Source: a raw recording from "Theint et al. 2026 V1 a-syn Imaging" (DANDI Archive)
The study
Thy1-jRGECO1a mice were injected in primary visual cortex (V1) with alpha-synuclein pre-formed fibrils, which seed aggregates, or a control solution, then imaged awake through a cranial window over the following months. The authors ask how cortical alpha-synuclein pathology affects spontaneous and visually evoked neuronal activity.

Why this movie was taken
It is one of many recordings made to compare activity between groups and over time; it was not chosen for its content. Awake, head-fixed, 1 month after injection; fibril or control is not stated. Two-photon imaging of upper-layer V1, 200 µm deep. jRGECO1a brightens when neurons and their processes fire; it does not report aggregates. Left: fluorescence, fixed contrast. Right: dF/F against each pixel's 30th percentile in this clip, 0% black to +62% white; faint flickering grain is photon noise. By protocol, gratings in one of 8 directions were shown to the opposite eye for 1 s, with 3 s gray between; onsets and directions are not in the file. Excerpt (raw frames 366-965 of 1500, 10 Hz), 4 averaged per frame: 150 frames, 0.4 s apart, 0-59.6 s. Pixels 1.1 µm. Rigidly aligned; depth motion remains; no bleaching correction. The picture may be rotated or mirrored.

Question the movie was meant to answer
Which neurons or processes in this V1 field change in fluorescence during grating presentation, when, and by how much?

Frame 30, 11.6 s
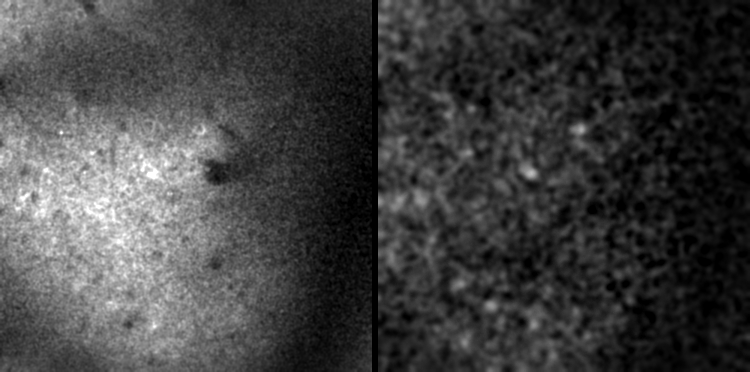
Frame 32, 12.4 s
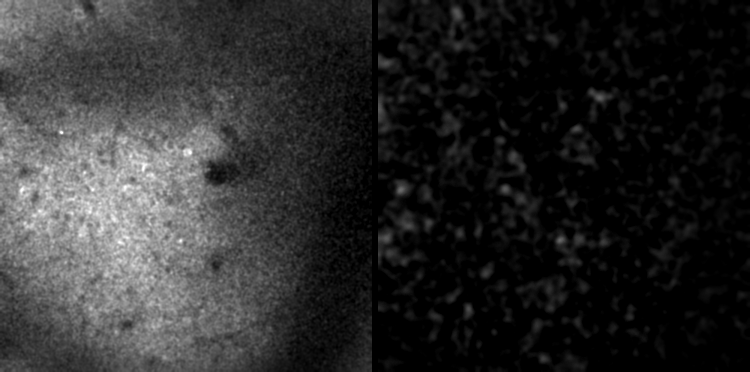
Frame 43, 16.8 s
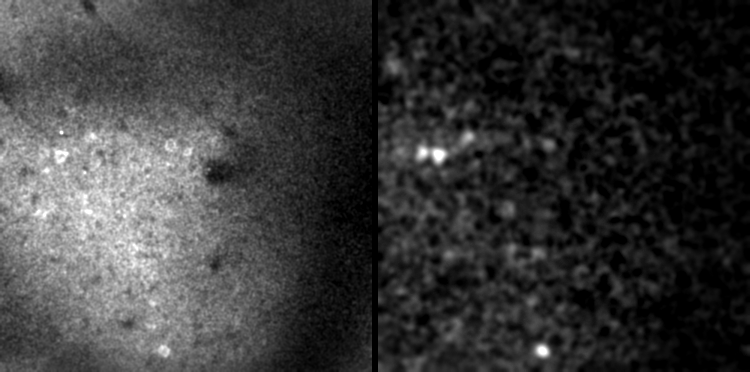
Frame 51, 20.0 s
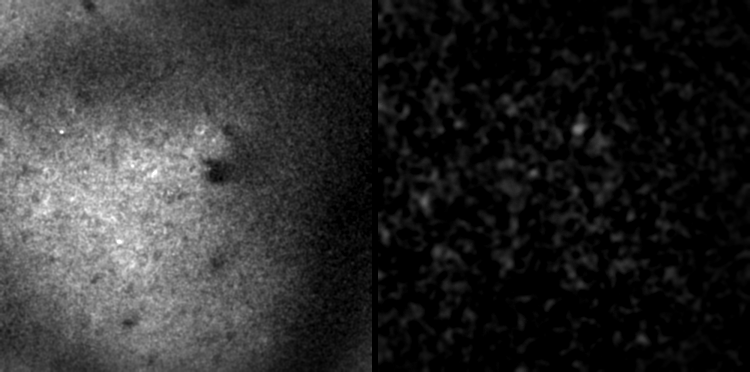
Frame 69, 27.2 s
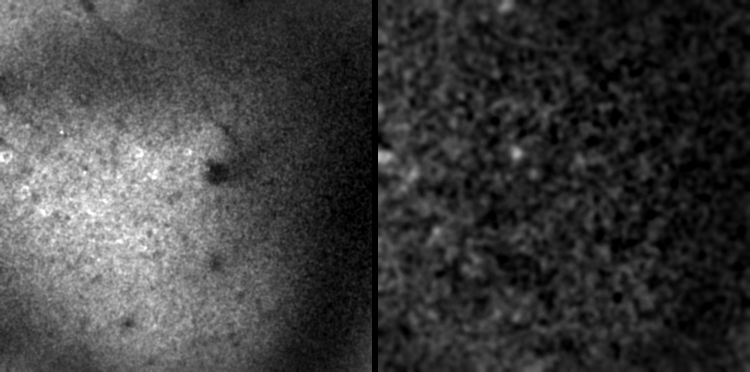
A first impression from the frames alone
One neuron brightens on most 4 s cycles, whatever direction was shown, and does so more reliably in the second half. Seen: the soma leads at 11.2, 19.6, 23.2, 31.2, 35.2, 39.2, 43.2, 47.2 and 55.6 s, always at the same place and usually for about 1 s. Neuropil around it is sometimes flat or falling (23.6, 36.0, 56.0 s). By the listed onsets, 3 of the first 7 cycles (3.2-27.2 s) and 6 of the last 8 (31.2-59.2 s) have a clear response. Known: many mouse V1 excitatory cells prefer some directions, so a narrowly tuned cell should skip most gratings in a shuffled set. Inference: it may be broadly tuned, or driven by contrast onset or stimulus-timed arousal. The rise in reliability could be a state change, the direction order, or slow drift into focus.

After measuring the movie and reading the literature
One visual neuron fires on most grating cycles
One brain cell in a mouse's visual cortex lit up on 12 of 15 four-second cycles that probably mark moving-stripe pictures, which is ordinary visual behaviour, and its apparent improvement over the minute is not statistically supported.

Two parts of the claim fail first. Direction cannot be tested, because neither onsets nor directions are in the file. A rise in reliability is not supported: above 0.2 dF/F the cell responds on 6 of 7 early and 6 of 8 later cycles; the contrast of 3 of 7 and 6 of 8 appears only at 0.3 or above, with Fisher p=0.31. Other tests of the rise give p between 0.09 and 0.57.

What is seen is a single soma near the central vessel that brightens on 12 of 15 cycles, against 6 of 28 off-beat windows. The listed times and place are right. My first shuffle used a grid read from the data, so I added independent ones. A test free of any chosen phase, with events and gaps preserved, gives none of 5,000 shuffles as locked, and the phase from either half predicts the other. A grid from the field away from the cell still gives 12 of 15, but with 11 of 28 off-beat (p=0.012). The rhythm survives regression of neuropil, field, image match and time.

Several measurements count against a clean, reliable responder. It is silent at 15.2 and 51.2 s and fires off the beat at least ten times. It fails my filter for reliable cells, at 0.43 off-beat hits. The image-match metric has some 4 s power, so stimulus-timed depth motion is unlikely but not excluded. Saturation in both panels prevents ranking large responses.

It is not unusual. A neighbour about 28 µm away has stronger 4 s power (24), and all five other movies contain locked cells. In those, only 2 of 140 locked ROIs show a strong rise and the medians are near zero. Neither later movie of this mouse shows a matching field.

Four of five other movies repeat their population response every eight trials, but this one does not, so direction could not be recovered indirectly. The 60 s excerpt sets where the halves fall and may have helped create the claimed rise; averaging blurs onsets to 0.4 s but would not produce a rhythm in one soma (inference).

That the clock is the grating, that vision rather than arousal drives the cell, and that its tuning is broad are inferences. The nearest opened paper (PMC6181368) already shows such cells with this indicator and stimulus; nothing is left as new except one more example. The source paper could not be opened. The grating log, unclipped data, pupil and running would settle the rest.

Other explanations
These overlap, so they need not sum to 100%.
1. A tuned cell with a favourable direction order: about 35%. Needs the grating log, which is absent. Population responses repeat every 8 trials in 4 of 5 other movies, not here (p=0.16; 0.62), so direction cannot be recovered. If the order did repeat, paired responses do not correlate (r=0.04).
2. Stimulus-locked depth motion: about 5%. For: 4 s power 7.9 in the image-match metric, r=0.25 with x shift. Against: shifts SD 0.2 px, rhythm survives regression, response confined to one soma. No z-stack to settle it.
3. Stimulus-timed arousal: about 8%. Untested; no pupil or running.
4. For the claimed rise: cut-off choice and chance, about 70%; real amplitude rise from state, about 15%; drift into focus, about 7% (static structure 0.975-0.98 between thirds v 0.985 interleaved; baseline ratio 1.044, 1.081, 1.058); direction order, about 8%.

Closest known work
Nearest opened: PMC6181368, Thy1-jRGECO1a mice, V1 layer 2/3, 8-direction gratings, 52% of cells responsive, single trials and OSI shown. Same indicator, area and stimulus type; differs in anesthesia, no injection, known directions. Nothing is left as new beyond one further example cell.
PMC7092962 (opened): about 50% of superficial V1 cells respond to gratings; different dye and timing.
PMC4460767 (opened): broadly tuned V1 interneurons; electrophysiology, different cell types.
PMC4040453 (opened): response reliability in V1 populations.
PMC9481246 (opened): behavioural state can look like representational change; longer times.
PMC12324519 and PMC3327881: could not be opened.

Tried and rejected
Averaging and excerpting: a 4 s cycle spans exactly 10 averaged frames, so sampling is in step with the stimulus; a faster whole-image signal folded down by averaging would not select one soma (inference). Averaging blurs onset to 0.4 s. The 60 s excerpt fixes where 'halves' fall, so the claimed rise could well be an excerpt and cut-off effect; the other 900 raw frames were not available. A split-point sensitivity test crashed in a check and was not rerun.
Repeated frames: none (minimum difference 10.9 grey levels).
Complementary tuning with the neighbour at (138,153): per-cycle Spearman -0.02, rejected.
The first ROI screen missed the target and mislabelled the neighbour as it; corrected in a check.
Direction recovery by 8-trial repetition failed here.

